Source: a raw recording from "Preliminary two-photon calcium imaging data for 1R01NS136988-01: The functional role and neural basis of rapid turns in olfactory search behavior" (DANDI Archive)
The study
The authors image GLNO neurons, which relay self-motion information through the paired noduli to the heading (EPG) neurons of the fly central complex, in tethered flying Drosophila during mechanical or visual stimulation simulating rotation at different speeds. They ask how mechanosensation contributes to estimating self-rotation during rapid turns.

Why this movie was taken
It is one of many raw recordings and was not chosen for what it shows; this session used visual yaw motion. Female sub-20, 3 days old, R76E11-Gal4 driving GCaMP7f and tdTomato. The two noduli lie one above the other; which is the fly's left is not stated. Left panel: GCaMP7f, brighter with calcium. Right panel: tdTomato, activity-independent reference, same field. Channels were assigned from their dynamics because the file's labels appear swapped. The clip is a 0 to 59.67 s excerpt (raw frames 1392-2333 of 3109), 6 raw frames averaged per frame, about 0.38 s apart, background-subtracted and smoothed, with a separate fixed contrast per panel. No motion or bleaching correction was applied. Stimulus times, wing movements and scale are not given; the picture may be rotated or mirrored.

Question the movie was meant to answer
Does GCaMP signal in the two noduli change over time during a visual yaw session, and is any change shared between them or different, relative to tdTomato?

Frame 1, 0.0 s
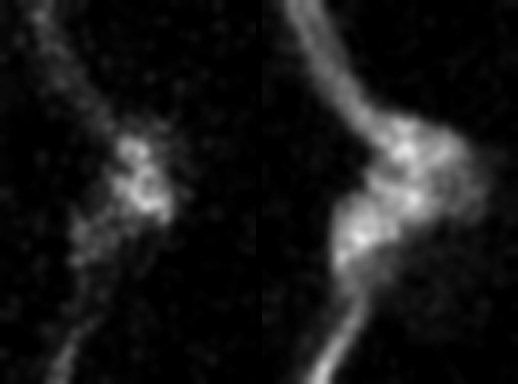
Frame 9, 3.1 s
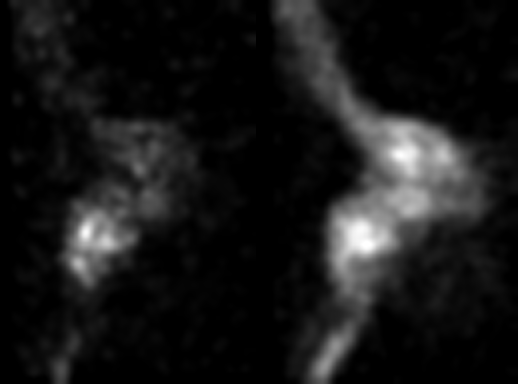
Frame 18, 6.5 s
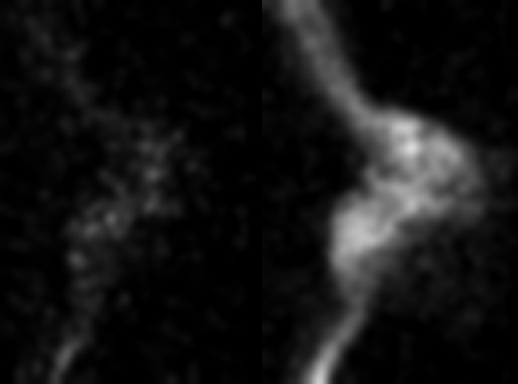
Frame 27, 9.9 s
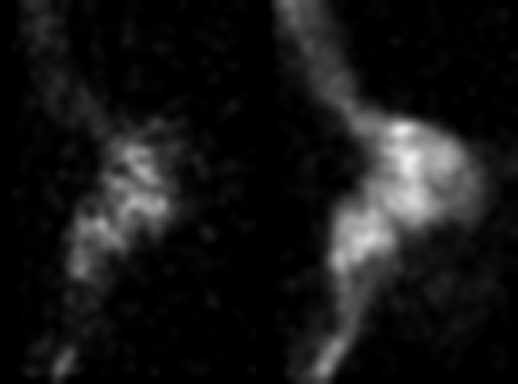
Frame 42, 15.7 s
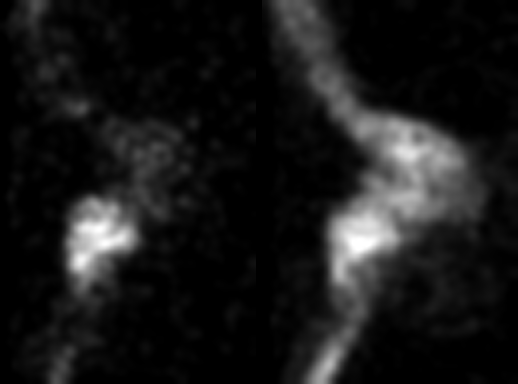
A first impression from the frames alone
Opposed nodulus activity recurs in a compound sequence about every 12.6 s. Frames: the upper and lower GLNO populations mostly alternate. One order of events comes round repeatedly: upper burst, short lower burst, upper run with a lapse, long lower burst, both low. Upper onsets fall near 7.5, 19.9, 32.5, 45.1 and 57.5 s, while tdTomato changes little. Established: GLNO cells bring self-rotation signals to the noduli, where PEN neurons receive them, so left-right imbalance could report turn direction. Inference: a repeating visual velocity waveform paces the cells. The order has several unequal segments, so it looks more like a structured stimulus read out with sign than a simple oscillator. The fly's optomotor turns, locked to the same stimulus, could produce the same pattern.

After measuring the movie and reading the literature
Fly turn-sensing cells alternate on a 12.6-second clock
In four recordings from three flying flies shown rotating visual scenes, calcium signals on the two sides of a self-motion relay took turns lighting up in a pattern that came round about every 12 to 13 seconds, probably because the display set the pace, although the display's timing was not available to check.

The tests that would settle the cause, regression on the stimulus and wingstroke records and a session in darkness, could not be run. What follows separates what is seen from what is inferred.

GLNO neurons feed the P-EN cells of the fly's compass (connectome passages). In this movie the two noduli are opponents: when one brightens the other usually darkens (r = -0.72; -0.67 with masks drawn without looking at calcium). The recurrence is real. The difference signal repeats near 12.6 s, a four-harmonic fit explains 72% of its variance, and cycles predict one another at r = 0.74. All five claimed onsets are there. The stated order is close in 3 of 4 complete cycles; the second is poorer.

A similar period appears in 4 of 4 visual movies from 3 flies, with best fits from 12.3 to 13.1 s, and in 0 of 2 mechanosensory movies, where an injected rhythm of 40% of variance was always detected. Those two movies come from other flies, so the contrast is not within one animal. On the session clock the alternation has similar phase in the four visual sessions (p = 0.003). Counting each fly once weakens this to p = 0.02-0.03, and to 0.09-0.12 if either polarity is allowed. I infer, at about 80%, that a repeating visual yaw programme sets the pace, directly or through the fly's turning. A rhythm generated by the fly is not excluded.

The first reader's further reading, that the unequal segments show a structured stimulus, is not established. With the fundamental removed, this movie matches the second session of the same fly (0.80; none of 148 shifted versions reached it) but neither other fly (-0.08, 0.23). The bursts could be the fly's own turns, individual response properties, or a stimulus variant given to this fly. Alternation itself does not need the 12.6 s rhythm, as mechanosensory movies alternate without it, weakly in one.

Cautions: the tdTomato side difference follows GCaMP at r = 0.93, probably crosstalk, and in movie 156 total tdTomato and image shift also covary with the difference. In the main movie shift, total tdTomato and sharpness do not carry the rhythm. The clip covers fewer than five cycles.

The record states the experiment but no results. The nearest opened paper shows nodulus flip-flopping in P-EN cells of walking flies (PMC5440168); locust equivalents are tuned to yaw direction (PMC10175609). What is left as new, within the papers I could search, is opponent activity in GLNO cells during flight with a recurrence near 12.6 s: an expected response in a new cell type and state.

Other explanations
1. The fly's own stimulus-locked turns drive or shape GLNO activity. About 50% as a substantial contributor (not exclusive of pacing). For: burst patterns vary between cycles and flies. Against: nothing; untestable without wing data.
2. Every segment of the compound order is a segment of one stimulus waveform common to all sessions (first reader's stronger claim). About 20%. For: residual prediction between cycles 0.53 in 153 and 0.26-0.27 in 154 and 169. Against: -0.16 in 156, and residual profiles of 153 match 0 of 2 other flies at zero lag (-0.08, 0.23). A waveform specific to sub-20 remains open.
3. Internal oscillator or behavioural rhythm not locked to the stimulus. About 12%. For: alternation also occurs in 2 of 2 mechanosensory movies without this period, and the per-fly, polarity-free phase test is not significant. Against: similar period in 3 of 3 flies, and aligned phase if polarity is taken as recorded.
4. Chance recurrence. About 3%. Against: surrogates and 3 of 3 replication.
5. Motion, focus, bleaching, averaging or acquisition artefact. About 3%. Against: opposite sign on the two sides, small global tdTomato and shift terms in the main movie, absent from mechanosensory movies. For: tdTomato side difference covaries (r 0.93); in 156 total tdTomato correlates -0.59 with the difference and shift 0.65.

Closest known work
Nearest: PMC5440168 (opened in passages): P-EN calcium flip-flops between left and right noduli as walking flies turn in darkness; the difference correlates with angular velocity (R = 0.65, 10 flies). Its text and Figure 2 caption say this is plotted. Same: opposed noduli, difference signal. Differs, and left as new: GLNO inputs rather than P-EN, tethered flight with visual yaw, and a recurrence near 12.6 s.
PMC10175609 (opened in passages): locust CL2 neurons (P-EN equivalents) raise firing for simulated yaw one way and lower it the other; proposes TN/GLNO as a possible input. Differs: species, cell class, electrophysiology.
PMC9477501 (opened in passages): connectome; four GLNO cells, providing input to PEN neurons. Anatomy only in the passages read.
PMC7793622 (opened in passages): LNa nodulus inputs carry directional airflow signals. Differs: other input cell type, airflow, flight trials excluded.
PMC6283239 and PMC11703117: seen in search only, not opened.

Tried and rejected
Chance recurrence: shuffled run lengths and AR(1) surrogates, refitted over 8-20 s; rejected in 4 of 4 visual movies for the four-harmonic fit, 0 of 2 mechanosensory.
Circular masks: redrawn from tdTomato alone; opposition and period remain in 4 of 4 visual movies.
Insensitive negative: injection shows the period would be found at 40% of variance.
Motion and focus: in the main movie shifts, total tdTomato and sharpness barely carry the period. Less clean elsewhere: shift up to 11% on one axis in 154; total tdTomato 9% and sharpness 10% in 156.
Averaging six raw frames could not create a 12.6 s cycle of this size by inference: that average suppresses activity near its own sampling rate, and calcium sensors are slow. Smoothing is spatial. Single-plane projection makes focus tilt possible. The excerpt limits the test to about 4.7 cycles of a roughly 198 s session; the rest was not available.
A universal compound waveform: not supported between flies.
An exact stimulus period: not claimed.
GLNO physiology paper: searched by topic and title, not found in the open subset.

